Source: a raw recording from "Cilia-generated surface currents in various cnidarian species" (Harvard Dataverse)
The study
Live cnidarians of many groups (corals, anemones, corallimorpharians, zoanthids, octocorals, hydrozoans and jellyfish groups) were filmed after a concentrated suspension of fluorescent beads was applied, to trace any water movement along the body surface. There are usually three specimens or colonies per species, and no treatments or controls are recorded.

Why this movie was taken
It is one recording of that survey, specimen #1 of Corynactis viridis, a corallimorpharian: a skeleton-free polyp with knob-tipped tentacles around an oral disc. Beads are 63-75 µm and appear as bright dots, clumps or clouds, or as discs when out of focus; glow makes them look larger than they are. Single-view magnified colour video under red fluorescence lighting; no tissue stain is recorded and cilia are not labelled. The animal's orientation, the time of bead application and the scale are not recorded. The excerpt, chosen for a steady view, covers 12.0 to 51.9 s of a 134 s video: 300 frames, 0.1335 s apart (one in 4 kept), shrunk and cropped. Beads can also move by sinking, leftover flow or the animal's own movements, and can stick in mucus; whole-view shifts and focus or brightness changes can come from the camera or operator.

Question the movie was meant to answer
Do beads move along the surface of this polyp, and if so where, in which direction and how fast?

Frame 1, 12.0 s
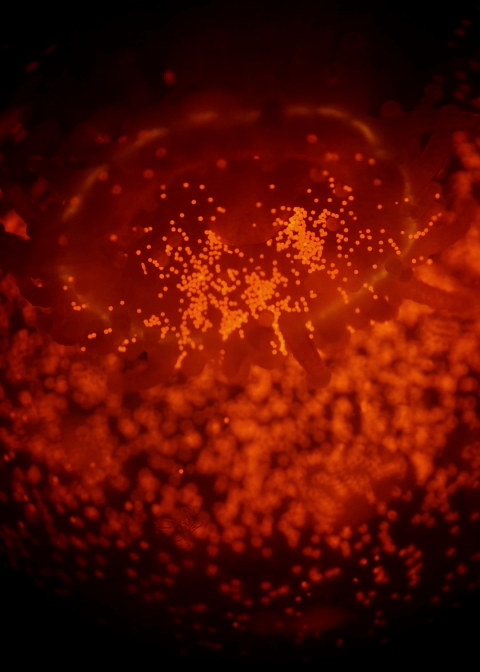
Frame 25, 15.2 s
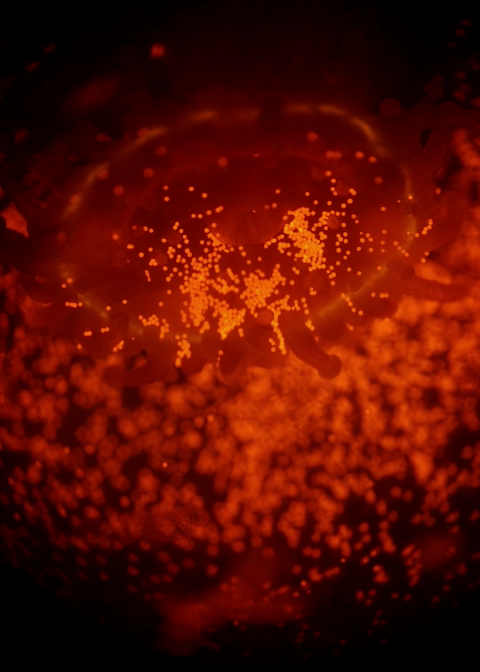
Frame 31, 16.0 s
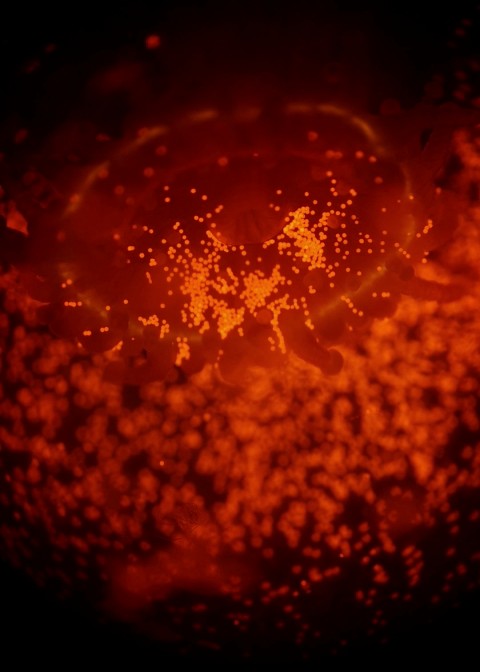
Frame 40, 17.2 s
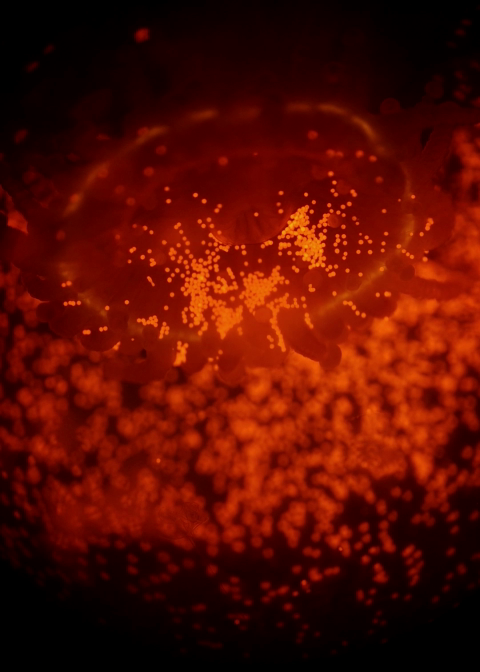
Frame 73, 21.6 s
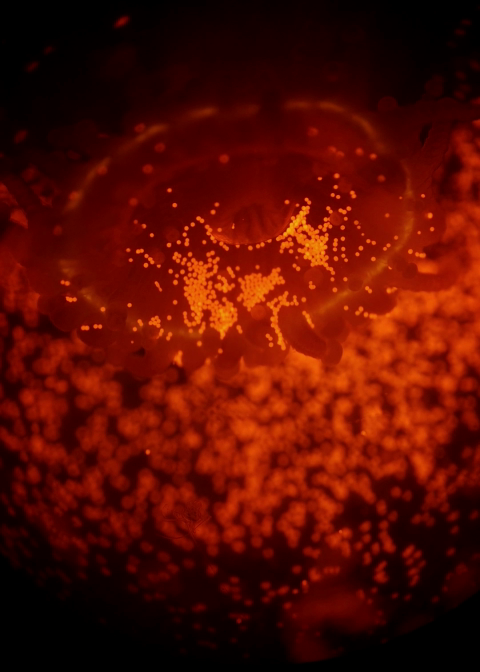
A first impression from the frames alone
A short bead rod travels outward past the clump while the near disc draws inward. Seen: a short rod of joined beads beside the large clump moves toward the margin over more than 30 s, roughly ten or more bead widths in all, turning as it goes and ending near the marginal chain. It still moves outward at about 38-45 s, when the near bead file and clumps are being pulled toward the mouth. Inference: motion against the tissue movement is strong evidence for a separate surface drive (cilia or mucus), and it shows that outward transport persists later than the summary implied and also on this flank.

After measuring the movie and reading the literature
A fleck glides outward over an inward-moving disc
On one jewel-anemone polyp, a small glowing rod crossed the outer disc and its rim towards the tentacles for 34 seconds while the skin there was drawn slightly the other way, so the skin did not carry it; a surface current is likely but was not tested directly.

First, what could not be tested: cilia are not visible, there is no control with stopped cilia, and the rod's height above the skin is unknown. The cause is therefore inferred. What can be tested is whether the skin carried the rod.

It did not. One bright rod was followed for 34 s, frames 1 to 257. It moved 74 px, about 13-14 bead diameters, towards the near margin at 1.7-2.6 px/s, roughly 27 um/s if a bead is about 69 um. The marginal ring beside it moved 19 px the other way, so the rod went from 69 px inside the ring to 12 px beyond it. A tentacle knob near its start also moved 7 px image-up, and settled beads barely moved. One viewing direction and frame skipping cannot create this relative motion. On the same stretch of ring, 12 tracks crossed outward, 11 besides the rod, and none inward (approximate ring line).

Two details change the first description. The rod is thinner than a bead, so it is probably a fleck or fibre. Its turning follows its path (r about 0.77), which does not by itself show shear between lanes.

Several measurements narrow the claim. Tracks within 40 px moving outward fell from 18 of 20 early to 3 of 14 in frames 201-257, and were slower than the rod. On the near outer disc in frames 131-257, 35 tracks went inward and 10 outward, clump beads and retraction included. A bead file further along the near side went inward throughout. So outward transport persists late for the rod and a few beads, not for the near disc as a whole.

A thin surface current, probably ciliary, is the best account, at about 0.75. Sliding down a tilted disc remains open, because the path is image-down and the paper's sinking limit allows it. Against that, 30 of 37 right-flank outer tracks went outward in frames 1-130. In other animals, outer tracks were outward in 197 of 296 (21 inward, specimen 3) and 111 of 241 (65 inward, specimen 2, mixed), without tissue subtraction.

The nearest paper opened, the source PMC13111671, already describes simultaneous mouthward and outward domains and a similar pattern in Corynactis, though its Fig. 7 caption groups C. viridis as primarily or exclusively mouthward. Outward movement is not new. What is left is outward transport across the rim while the rim retracts, in one specimen. Repeating the ring subtraction in the other two specimens is the useful next test.

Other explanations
1. Tissue carried the rod: rejected; ring, knob and streaks near its path moved the other way. 0.02.
2. Camera or whole-view drift: rejected; settled beds moved no more than 1 px per 50 frames against 11-17 px for the rod. 0.01.
3. Sinking or sliding down a tilted disc. For: the path is image-down, orientation is unknown, far-side beads also move image-down, which there is mouthward, and the tested ring crossings all lie on this same image-down flank. The paper's sinking limit, under 1 cm/min or about 167 um/s, does not exclude it. Against: right-flank beads go sideways and outward; specimen 3 spreads outward on several flanks, though that is another animal. 0.12.
4. Leftover flow, or rod floating above the skin. Against: it stays as sharp as surface beads, keeps a steady speed for 34 s and ends on surface beads; height was not measured. 0.05.
5. A mucus strand pulled from the tentacles. The rod ended at a bead clump beyond the ring; no strand is seen, but clear mucus would be invisible. 0.05.

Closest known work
PMC13111671 (opened) is the nearest: same dataset and species, simultaneous inward and outward domains on oral discs. Left as new: outward transport over the marginal ring measured against a margin moving the other way, in one specimen.
Lewis & Price 1976, cited there (original not opened): corals vary in flow towards or away from the mouth.
PMC13319206 (not opened, abstract only): ciliary flow at black coral surfaces.
PMC7200650 (not opened, abstract only): ciliary vortices over Porites.

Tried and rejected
First rod tracker jumped to the ring glow after about frame 174; redone by local matching and checked by eye. From about frame 270 it sits on the bead clump; unused. Ring ridge readings in other columns jump onto beads or tentacles, so only x 162-176 was used for the rod; the crossing count uses a line through five readings or estimates, with a 3 px margin. The claim of a broad persistent lane was dropped: companions fell to 3 of 14, with 0.12-0.39 of the rod's speed. The bead file at x 262-290 went inward in every window and was outside the crossing test; whether it rides on a tentacle or skin was not tested. Specimen 2's truncated output was rerun and is mixed. Searches found nothing closer than the source paper.
Excerpting: one viewing direction, one frame in 4 kept and 2.25x shrinking cannot reverse the rod against the ring in the same frames. Foreshortening affects the speed in um/s, and the 40 s excerpt cannot show how long outward travel lasts. Pooling in image coordinates mixes clump beads, bead flow and tissue retraction.

